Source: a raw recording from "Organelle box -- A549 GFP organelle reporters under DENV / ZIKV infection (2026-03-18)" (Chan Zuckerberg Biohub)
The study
Live A549 human lung adenocarcinoma cells, each well carrying one GFP-tagged organelle marker, were imaged every 6 hours on a spinning-disk confocal under Dengue virus, Zika virus or no infection, to build a collection of organelle images over time. With this marker there are 9 Dengue fields (well C6), 9 Zika fields (D6) and 18 uninfected fields (A6, B6).

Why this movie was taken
It is one field of the Dengue well, not chosen for what it shows. Left panel: GFP-tagged RAB11A, marking recycling endosomes, as a maximum projection that may not span the whole cell depth. Right panel: label-free phase of the same field, one plane, reconstructed from brightfield. There are 4 frames, at 0, 6, 12 and 18 h after the first; filming began a few hours after virus was added, dose not given. Scale 0.353 µm per pixel. Fluorescence is reduced in size, with fixed contrast and gamma 0.7; the brightest parts can saturate. Bleaching, drift and focus are uncorrected. No channel reports which cells are infected, and cells can move, divide or detach unseen between frames.

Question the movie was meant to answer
Do the RAB11A signal and the cells' appearance change over 18 h in a Dengue-treated well, and if so, how?

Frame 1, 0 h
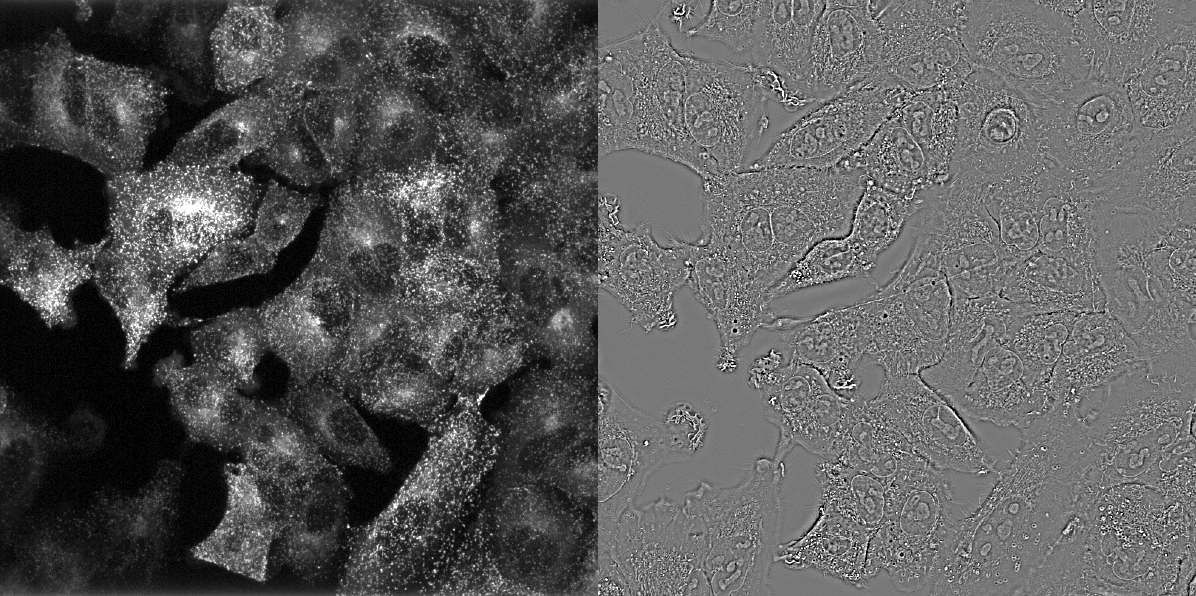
A549 cells, a lung epithelial cancer line, use RAB11A to return internalised membrane and receptors to the surface. In its GTP-bound form, this small GTPase sits on recycling endosomes and recruits effectors linking them to motors: vesicles typically gather near the centrosome, then travel outward to fuse with the plasma membrane. Dengue virus enters by endocytosis and copies its RNA on remodelled ER; in other work some dengue strains pass through RAB11 endosomes before uncoating, while RAB11A helps the related hepatitis C virus leave cells [PMC4810254]. The experiment asks whether recycling endosomes or cell shape change as infection could progress.

At this first time point the recycling system looks intact. Most cells carry many separate RAB11A puncta spread through the cytoplasm, with denser accumulations beside the nuclei, probably the pericentriolar recycling compartment; several cells, including a small one beside a gap, concentrate part of it in a compact spot near the nucleus. Puncta reach into the tapered tip of a strongly labelled cell at the gap, consistent with delivery to the periphery. Marker level differs widely between neighbours, probably from uneven expression, so brightness alone cannot identify infection.

Most cells are flat and adherent, with clear nuclei and nucleoli, in an incomplete sheet. Granular, bleb-like clusters at some free edges could be retraction or local damage. Early infection remains possible without visible effects.

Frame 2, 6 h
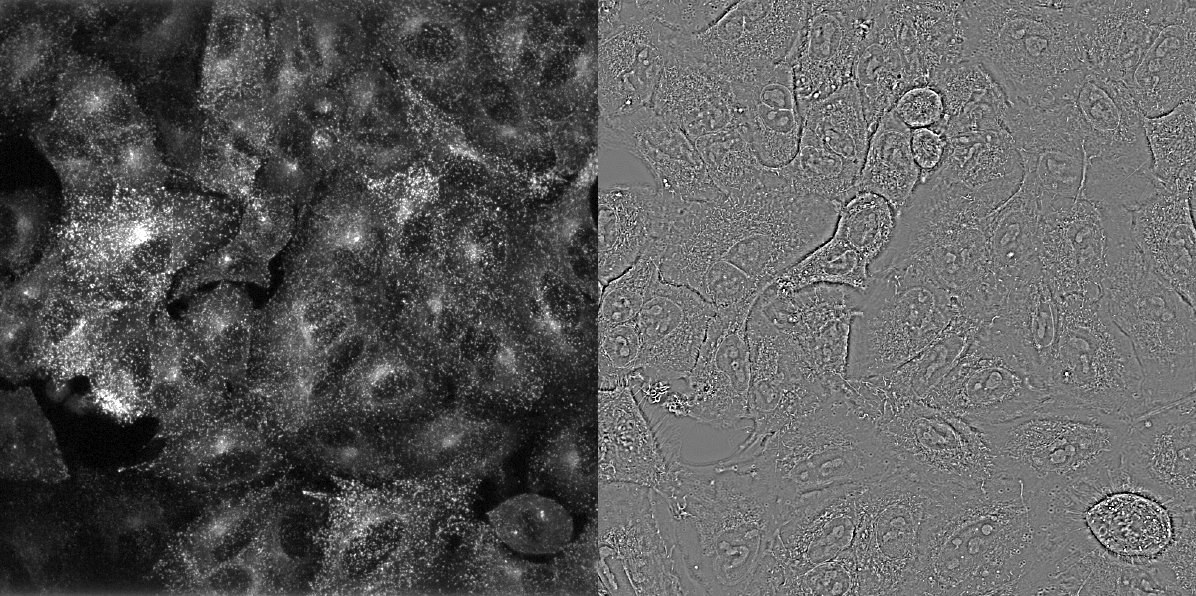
The A549 sheet is closing its gaps over these 6 h, so the cells are still motile and able to spread. Flat cells now cover most of the open space, cutting the bare area at least sixfold, and the strongly labelled group has lost its tapered tip and broadened into its neighbours; migration, spreading and perhaps division could all contribute. Few granular clusters remain, mainly beside one of the two remaining gaps, which argues against spreading damage.

The recycling system stays punctate, but more cells now show a compact juxtanuclear RAB11A spot, probably endosomes gathered near the centrosome. In the brightest group, the pool falls to half its peak about 5 µm from its centre, against about 7 µm before. Changes in cell shape or focus could also sharpen these spots. One strongly labelled cell packs RAB11A vesicles against its margin at the gap, possibly supplying membrane there.

A large rounded cell with retraction fibres carries two RAB11A spots about 11 µm apart, on either side of a RAB11A-poor centre. It is probably in mitosis, when RAB11 endosomes in other cells gather at spindle poles. Two smaller rounded cells touch each other and each holds a RAB11A cluster, which suits recent daughters better than detaching cells, though no division was seen. None of this is specific to dengue.

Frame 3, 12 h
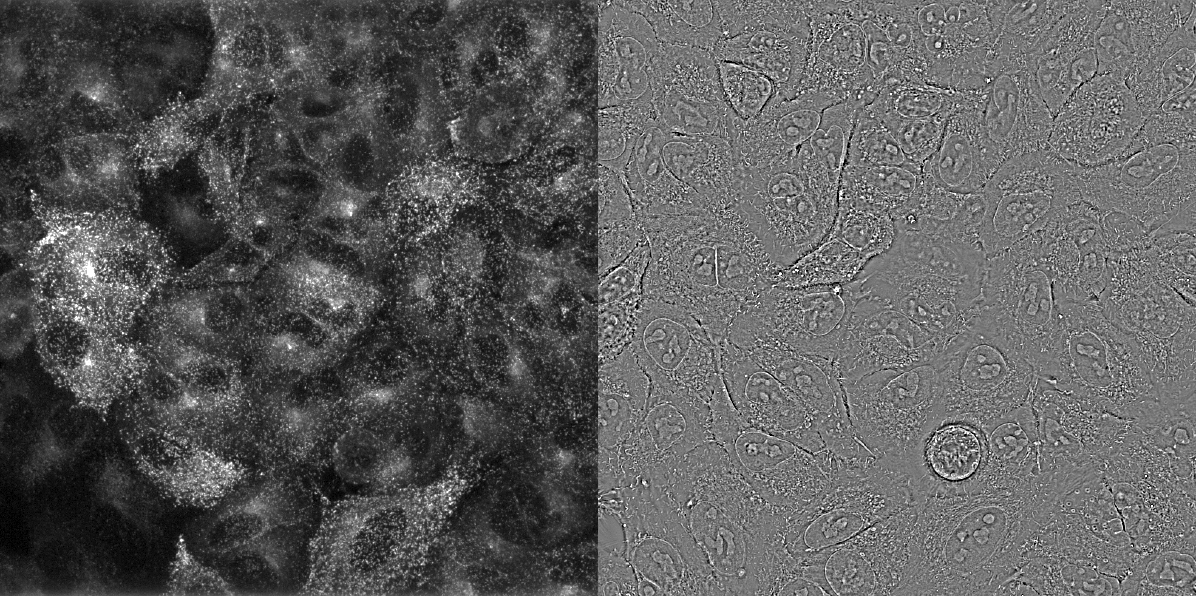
The A549 sheet has become nearly continuous: weakly labelled cells now occupy the large gap beside the strongly labelled group, whose granular clusters are gone, and the other gap has closed too. Migration and spreading probably did this, so these cells keep their motility and adhesion, with no spreading cytopathic effect.

The recycling system keeps its layout, with scattered RAB11A vesicles around compact juxtanuclear spots in many cells. One strongly labelled cell still crowds its vesicles to one side although it now borders other cells. If it is the cell that faced the gap, its nucleus has moved about 35 µm and the vesicles lie on a different side of it, so the crowding did not simply persist at the old edge and does not need open space.

The earlier rounded cells are no longer round. Small flat cells lie where the smaller pair was, favouring respread daughters over detachment, though the divisions themselves went unseen. Another cell has rounded up, probably for mitosis, with weak RAB11A and no clear paired spots. A second, broader cell shows no discernible nucleus and has sparse RAB11A puncta over a diffuse signal, perhaps also in early mitosis. Nothing here identifies infection; slow or sparse infection remains possible.

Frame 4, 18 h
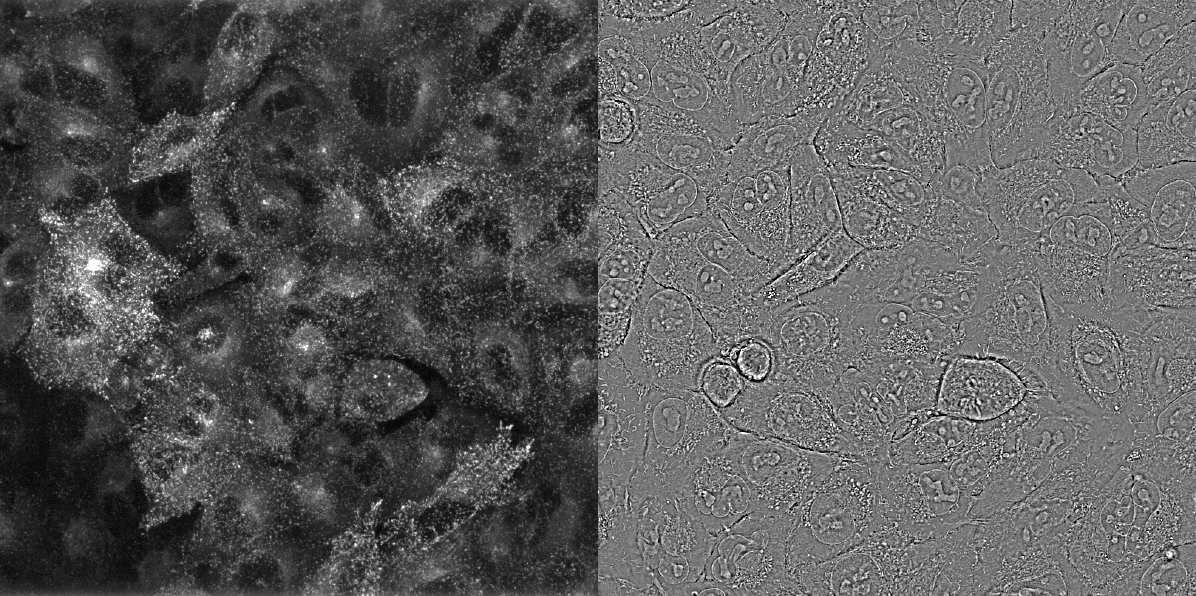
The A549 sheet remains alive and dividing, without field-wide cell loss. Two small rounded cells touch where flat cells lay before, probably newly divided daughters, though their division was not seen.

About 90 µm away, one cell has drawn into a compact, sharply bordered shape with retraction fibres, leaving a RAB11A-poor cleft between itself and its neighbours. It carries three bright RAB11A spots among fine puncta, probably clustered endosomes. No nucleus or nucleoli are discernible in it, which favours rounding for mitosis, but respreading afterwards or retraction under stress remains possible. Compact cells beside such clefts also occur in an uninfected well of this experiment, so the shape is not evidence for dengue damage.

Elsewhere recycling endosomes keep their scattered and juxtanuclear pools. The brightest cell group keeps a compact juxtanuclear spot much like the one 6 h earlier, while another strongly labelled cell has narrowed, with vesicles filling a process that now ends in spikes. Vesicles in the previously one-sided cell's area look more dispersed, suggesting its polarity was temporary. Over 18 h, cells changed individually, with no common RAB11A shift; slow or sparse infection is not excluded.

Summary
RAB11A directs recycling endosomes from the region near the centrosome to the plasma membrane, returning internalised membrane and receptors. At 0 h, A549 cells formed a gapped sheet, with RAB11A puncta throughout the cytoplasm, denser juxtanuclear pools and compact spots in several cells. By 6 h the cells had largely closed the gaps, and more of them showed compact juxtanuclear spots. One cell crowded vesicles at a remaining gap, while a rounded, probably mitotic cell carried two RAB11A spots about 11 µm apart. By 12 h the sheet was nearly continuous. Small flat cells lay near the earlier rounded pair's site, and another cell had rounded up.

At 18 h a rounded pair, probably new daughters, had appeared. About 90 µm away, one compact cell, possibly mitotic, held three bright RAB11A spots. Recycling endosomes kept their scattered and juxtanuclear pools throughout, while individual cells changed shape, position and vesicle distribution. The sheet stayed adherent, without widespread damage.

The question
The movie answers partly. Appearance changed: gaps closed from 0 to 12 h, and cells rounded at 6, 12 and 18 h, consistent with migration and division. RAB11A distribution also changed, with more compact spots at 6 h than at 0 h, but this rise was modest and had fallen back by 12 h; later rearrangements were individual, with no progressive shift shared by most cells. Changes in brightness are uninterpretable given bleaching, focus and cell movement.

The movie alone cannot show whether dengue caused any of this: it has no infection marker, and the dose is unknown. In two uninfected fields of the same experiment the gaps also narrow or close, rounded or compact cells also appear, and the number of compact RAB11A spots varies as much between frames, so none of these changes requires dengue. Lack of widespread damage by 18 h does not exclude infection, because dengue can replicate before visible cytopathic effects.

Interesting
1. Juxtanuclear RAB11A became compact in more cells as gaps closed (0 to 6 h). Crowding might reorganise recycling around the centrosome. Confidence is low: the rise did not last as the sheet filled, two uninfected fields showed no consistent rise while filling, and cell height and focus could contribute. Z-stacks with a centrosome marker, at controlled densities with and without virus, would test it.

2. Two small cells near the centre stayed compact from 0 to 12 h while neighbours spread; at 18 h one narrow cell remained there and the other had probably flattened beside it. Their persistence is fairly clear, but their identity at 18 h is less so. They could be weakly adherent, compressed by neighbours or stressed. Frequent imaging with adhesion and death markers would distinguish these.

3. The compact cell with bright RAB11A spots at 18 h lies about 25 µm from the site of the cell rounded at 12 h. It could be a respreading daughter, or a different cell entering mitosis or under stress. Confidence in any link is low. Imaging every few minutes with a DNA marker, then staining for dengue protein, would test lineage and infection.

